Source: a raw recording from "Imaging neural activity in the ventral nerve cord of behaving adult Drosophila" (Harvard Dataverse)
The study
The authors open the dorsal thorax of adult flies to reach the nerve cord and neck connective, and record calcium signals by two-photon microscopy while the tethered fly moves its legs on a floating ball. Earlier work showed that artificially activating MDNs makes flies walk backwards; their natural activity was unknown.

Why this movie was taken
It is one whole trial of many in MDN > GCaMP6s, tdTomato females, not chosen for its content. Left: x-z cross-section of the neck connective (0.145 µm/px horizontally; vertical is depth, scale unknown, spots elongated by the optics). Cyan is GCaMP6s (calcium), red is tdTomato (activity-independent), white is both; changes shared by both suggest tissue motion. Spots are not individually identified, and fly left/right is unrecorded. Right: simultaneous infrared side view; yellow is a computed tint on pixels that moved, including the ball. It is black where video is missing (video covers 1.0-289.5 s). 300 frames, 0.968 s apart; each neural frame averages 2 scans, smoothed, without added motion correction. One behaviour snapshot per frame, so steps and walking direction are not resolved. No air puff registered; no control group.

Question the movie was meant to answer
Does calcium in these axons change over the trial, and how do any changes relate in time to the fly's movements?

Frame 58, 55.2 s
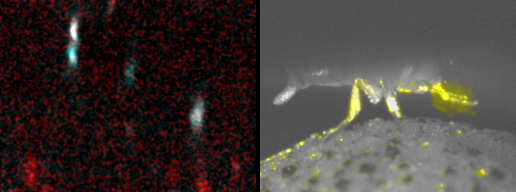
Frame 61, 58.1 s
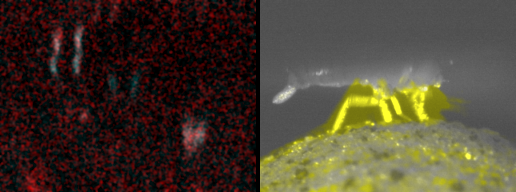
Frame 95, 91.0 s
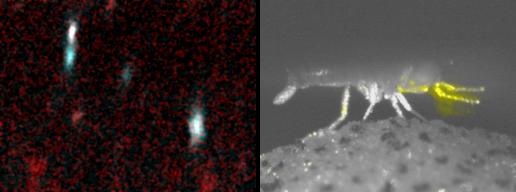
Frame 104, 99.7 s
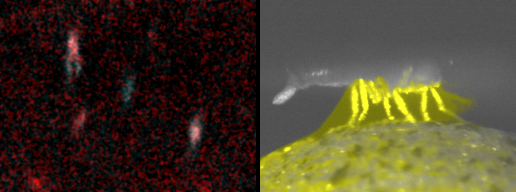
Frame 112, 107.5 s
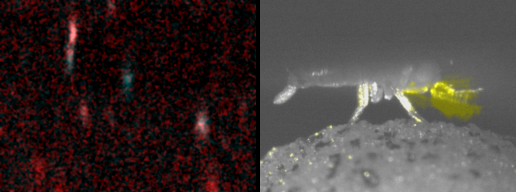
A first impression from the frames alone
Two kinds of stillness: high calcium with forelegs planted, low calcium with a foreleg held up or only just resting. The notes pool all still moments and find no relation to calcium. The still frames may divide by posture. At 49.4, 65.8, 214.9, 239.2 and 264.3 s the visible forelegs reach the ball and both bundles are GCaMP6s-rich. At 164.6, 186.9 and 206.2 s the body is equally still, but one or more forelegs are extended and appear to hang clear of the ball, as in a pause within rubbing, and both bundles are tdTomato-rich. At 189.8 s calcium is low and the foreleg tip seems barely placed. If this holds, calcium may follow standing after a walk, or foreleg load, and averaging the two postures would hide it. This rests on a few sampled frames and was chosen after looking.

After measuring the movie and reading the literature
Foreleg placement does not explain neuron calcium levels
In this recording, calcium in the fibres labelled as backward-walking neurons was sometimes low and sometimes high while the fly stood still with its front legs on the ball, so planted legs do not predict high activity, though a weak link could not be ruled out.

Posture does not sort still moments into high and low calcium in this trial. The decisive limits come first: full-rate foreleg contact and walking direction cannot be measured here, and the still periods amount to 18 scored bouts from one fly.

The first reader proposed that planted forelegs go with high calcium and a lifted foreleg with low calcium. Their cited frames are mostly as described: 347-510 in the five planted frames, 91-216 in the four low ones, against a median of 267. One low frame, 197, looked planted to me.

Scoring all 61 still frames from shuffled foreleg crops gave 39 planted, 16 raised and 6 ambiguous. Planted calcium ranged from 88 to 566, raised from 91 to 361. Five of 11 planted bouts were at or below the 27th percentile. The test named in the finding is one of them: at 76.5-79.4 s the visible forelegs are planted, the legs are still, and calcium is at the 3rd percentile. Rubbing forelegs held in the air can accompany high calcium, 409-592, though those legs are moving.

Some results lean the reader's way. Planted frames are higher on average (AUC 0.70), none of seven raised bouts passed the 62nd percentile, and fly 2 leans the same way in six frames. The difference was not significant (shift 0.42, bout p = 0.18), nor after relabelling doubtful frames in the reader's favour (shift 0.10, bout p = 0.21). But an effect of the size seen would be detected only 13% of the time, so a weak bias stays open at about 12%. In another trial of the same fly, planted still frames 72-74 were low.

Tissue motion is not the main cause: from low to high planted frames green triples, red rises about a sixth, and the middle spot is flat. Left-over signal is not enough, because calcium climbs from 322 to 566 in stillness at frames 220-225. Excerpting a few stills from slow transients (autocorrelation 0.91 at one frame) is the likeliest origin of the clean split; that is inference.

What drives the transients is untested here. The nearest paper, the source, links MDN events to brief backward walking. The passages read there and in three related papers do not treat MDN calcium by standing posture, and with the split failing, nothing new remains.

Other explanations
1. Strict posture code (planted high, raised low). For: the cited frames. Against: 5 of 11 planted bouts low; fly3_1622 frames 72-74. About 2%.
2. Weak, graded bias by planting or load. For: AUC 0.70; 0 of 7 raised bouts above the 62nd percentile; fly 2 direction. Against: no labelling reached significance; adding foreleg-moving frames as raised gives bout AUC 0.50, 11 vs 15 bouts, p = 1.0. About 12%; not excluded.
3. Left-over calcium from the last movement. For: slow autocorrelation. Against: pre-bout level vs bout level Spearman 0.24, p = 0.33, 18 bouts; calcium climbs 322 to 566 in stillness at 220-225. Possible part-contributor.
4. Tissue motion or focus. For: green-red correlation 0.62. Against: low to high planted frames, green 152 to 470, red 256 to 299, middle spot 34 to 33. Not the main cause.

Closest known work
Nearest: PMC6197219 (opened), same recordings: MDN calcium with backward walking; no standing-posture analysis in passages read. Since the posture split failed, nothing is left as new.
PMC9605690 (passages opened): a very small fraction of descending neurons encode resting, speculated to set postural tone; not MDN, not split by foreleg contact in passages read.
PMC10076225 (passages opened): ascending neurons encode resting and foreleg behaviours; joint angles explained no AN activity; different cells.
PMC7710706 (passages opened): MDN target neurons drive hindleg stance and swing; activation, not natural MDN activity in standing.

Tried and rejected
Needed tests. Run: blind-crop scoring, circular shift and bout test, red and middle-spot control, label sensitivity, red-normalised ratio and power, other movies. Not runnable: foreleg contact at full video rate, walking direction, all trials and flies. Stop- and start-aligned averages: main movie inside the shift null; elsewhere isolated excursions (other3 dips at stops and before starts; other2 only 2 events each), no consistent pattern. Could processing produce it? Averaging two scans, smoothing and one snapshot per 0.97 s blur timing and can hide small foreleg moves; fixed contrast and clipping compress only the brightest frames; excerpted stills are the likeliest source of the apparent clean split. Crops were shuffled, but I had already seen the nine cited frames; far forelegs are partly hidden.

